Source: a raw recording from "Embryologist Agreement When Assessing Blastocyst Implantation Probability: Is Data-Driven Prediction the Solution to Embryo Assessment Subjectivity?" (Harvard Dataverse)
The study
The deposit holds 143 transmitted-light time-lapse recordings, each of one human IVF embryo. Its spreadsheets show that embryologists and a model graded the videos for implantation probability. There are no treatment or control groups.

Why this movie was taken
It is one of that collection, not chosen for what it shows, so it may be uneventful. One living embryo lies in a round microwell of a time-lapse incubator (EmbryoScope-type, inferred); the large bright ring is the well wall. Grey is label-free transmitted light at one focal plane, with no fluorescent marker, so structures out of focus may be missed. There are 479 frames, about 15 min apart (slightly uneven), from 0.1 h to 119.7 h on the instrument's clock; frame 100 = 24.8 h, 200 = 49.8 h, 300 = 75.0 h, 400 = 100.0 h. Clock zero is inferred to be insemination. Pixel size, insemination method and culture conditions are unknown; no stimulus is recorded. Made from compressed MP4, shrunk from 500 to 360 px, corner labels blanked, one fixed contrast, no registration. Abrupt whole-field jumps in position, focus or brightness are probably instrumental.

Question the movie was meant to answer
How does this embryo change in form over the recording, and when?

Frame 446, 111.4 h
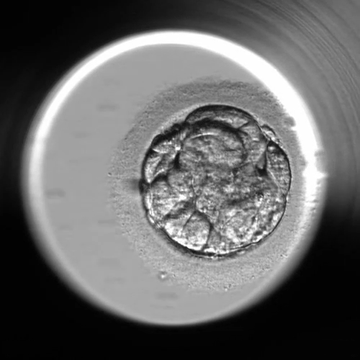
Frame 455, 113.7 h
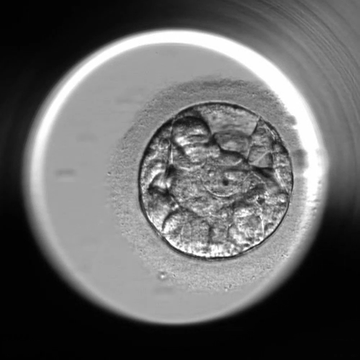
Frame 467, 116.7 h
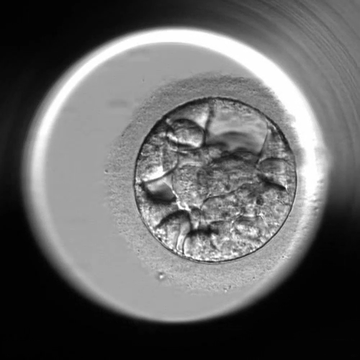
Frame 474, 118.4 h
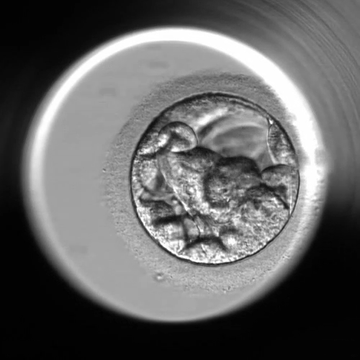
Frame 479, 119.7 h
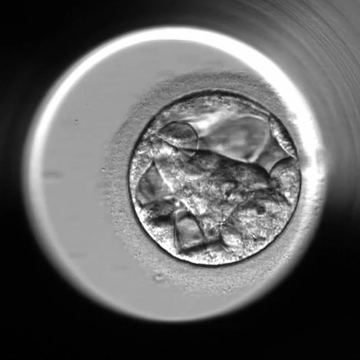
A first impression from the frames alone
Some clear compartments could be intracellular vacuoles rather than pieces of blastocoel. Seen: several clear compartments lie directly against the outer rim, are bounded by thin walls and enlarge separately. At 119.7 h the upper one has a sharp, rounded, bubble-like right border, while a small angular space lies beyond it. The notes weigh fluid pockets, face-on stretched cells and, in the summary, strands. Inference: swollen or vacuolated outer cells would also be clear, rounded and slow to merge, and could swell the embryo without one shared cavity. The continued steady expansion still makes ordinary blastocoel fluid more likely.

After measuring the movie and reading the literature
Clear blastocyst pockets are probably ordinary cavity fluid
The clear pockets that appear in this human embryo late on day five most likely are fluid collecting between cells as the normal blastocyst cavity opens, but a single focal plane without markers cannot rule out large vacuoles inside cells.

Two decisive tests cannot be run here: whether the clear spaces lie inside or between cells (no focal stack, dye or tracer), and whether they join (the recording ends). A third, fading of a dividing wall, proved unusable. What follows is therefore a best reading, about 80% likely.

Late on day five this embryo opens from a compact mass into a blastocyst. From about frame 446 (111.4 h) clear compartments appear at the top, left and lower left and grow to the last frame. The upper one goes from about 910 to 2158 px between frames 450 and 467 and the left from about 562 to 832 px between 467 and 479, while embryo radius rises from about 71 to 88 px. That expansion does not separate cavity fluid from vacuoles. The upper area is mottled at first, so part may be a thin cell seen face-on. By frame 479 it is not against the rim: a granular band, presumably stretched trophectoderm (inference), lies outside it.

Shape gives moderate support for fluid between cells. Three of seven compartment outlines (upper at 450, left and right at 479) have corners sharper than any of three round vesicles from sister movies, and resemble pockets in CDYK_1028 and HFNN_1052. The right-hand space is also concave, with cells bulging into it. The other four outlines overlap a vesicle squeezed by its neighbour, so shape alone cannot exclude vacuoles. Vacuoles are described as nearly circular in human embryos (PMC9627164).

Sister embryos show the later stage missing here. All three have angular pockets; CDYK and HFNN go on to one cavity in the plane, and SDYT_1492 does not by its end. Curved lines in CDYK's cavity look like borders of face-on cells, which is also a likely reading of the 'bubble-like' line at frame 479; that line arose within the clear area.

A wall across the upper area falls in contrast from about 70-78 to 6, but rim sharpness fell and then doubled over frames 461-479. Refocusing, tilt and opening cannot be told apart. The compartments themselves persist through the focus change and are not made by it.

Two small features stay open: a round body that seems to clear, perhaps a swollen cell, and one D-shaped pocket that disappears by about frame 459.

Multi-point cavity formation, including vesicle secretion, is published in mouse (PMC6912163), and coarsening of lumens is modelled (PMC8445475); human blastoid work also describes vacuoles (PMC13287814). Strands are common in human blastocysts (PMC10366360). The record does not mention the feature and the source paper could not be found. This is an ordinary example of early cavitation, with little new left in it.

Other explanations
1. Part of the early upper area (446-457) and the curved line at 479 are thin stretched cells or their borders seen face-on. FOR: mottled texture at 450 (SD 15.0), straight side borders, granular outer band later. AGAINST: SD falls to 7.5 by 479. About 50%; compatible with the main explanation. Untested: depth.
2. The main compartments, or at least one of them, are intracellular vacuoles or vacuolated outer cells. FOR: fairly smooth contents, thin walls, separate growth, cytoplasm outside (also expected of trophectoderm around a cavity); 4 of 7 outlines overlap a squeezed vesicle in corner sharpness. AGAINST: 3 of 7 outlines sharper than any of the 3 vesicles; concave right space; same pocket stage in CDYK and HFNN. About 10%.
3. A swollen or degenerating cell lies among the pockets. A round body at upper left (about 878 px, circularity 0.86, corner 104 [73-110]) projects into the upper cavity and looks more transparent over frames 470-479, resembling bodies in HFNN 544-566. About 40% for that one body; its clearing was judged by eye while focus was changing.
4. Artefact as sole cause: under 3%. Focus changes which walls are seen, but the spaces persist for hours and enlarge.

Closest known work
Nearest opened: PMC6912163 (passages), mouse. Same: several lumens before one cavity ('multipoint origin', 'multiluminal stage'). Differs: mouse, fluorescent membranes; also reports cytoplasmic vesicle secretion, so a vesicle contribution is already in print. Left as new here: nothing beyond a label-free human example.
PMC8445475 (opened, passages): model of blastocoel formation by coarsening of pressurised lumens at cell-cell contacts, citing Dumortier 2019 (not opened). Differs: theory, micron-sized lumens.
PMC13287814 (opened, passages): human blastoids plus mouse and human blastocysts; intracellular vacuoles several microns wide and suggested exocytosis into microlumens. Differs: small vacuoles by EM and live dyes.
PMC9627164 (opened, passages): human day 3-4 vacuoles in time-lapse, defined as nearly circular, membrane-bound and refractive. Differs: round and earlier.
PMC10366360 (opened, passages): cytoplasmic strings in 81.2% of human embryos at the blastocyst stage. Differs: passages read do not treat separate compartments.
PMC9366165 (abstract only, not opened): strings between inner cell mass and mural trophectoderm.

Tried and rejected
Fixed 9-px corner test: gave vesicles 127-147 degrees, but it favours large outlines; the scale-free version with jitter lowers the squeezed HFNN vesicle to 93 and narrows the claim to 3 of 7 outlines. Circularity alone: overlaps (main 0.72-0.88 at 467-479 apart from the right space at 0.44; HFNN left vesicle 0.77). Wall fading as evidence of merging: rejected after rim sharpness showed refocusing over the same frames. Texture as a fluid test: works for the upper area only. Not run: blinded or automatic outlining, and measuring round bodies beyond the 3 drawn.

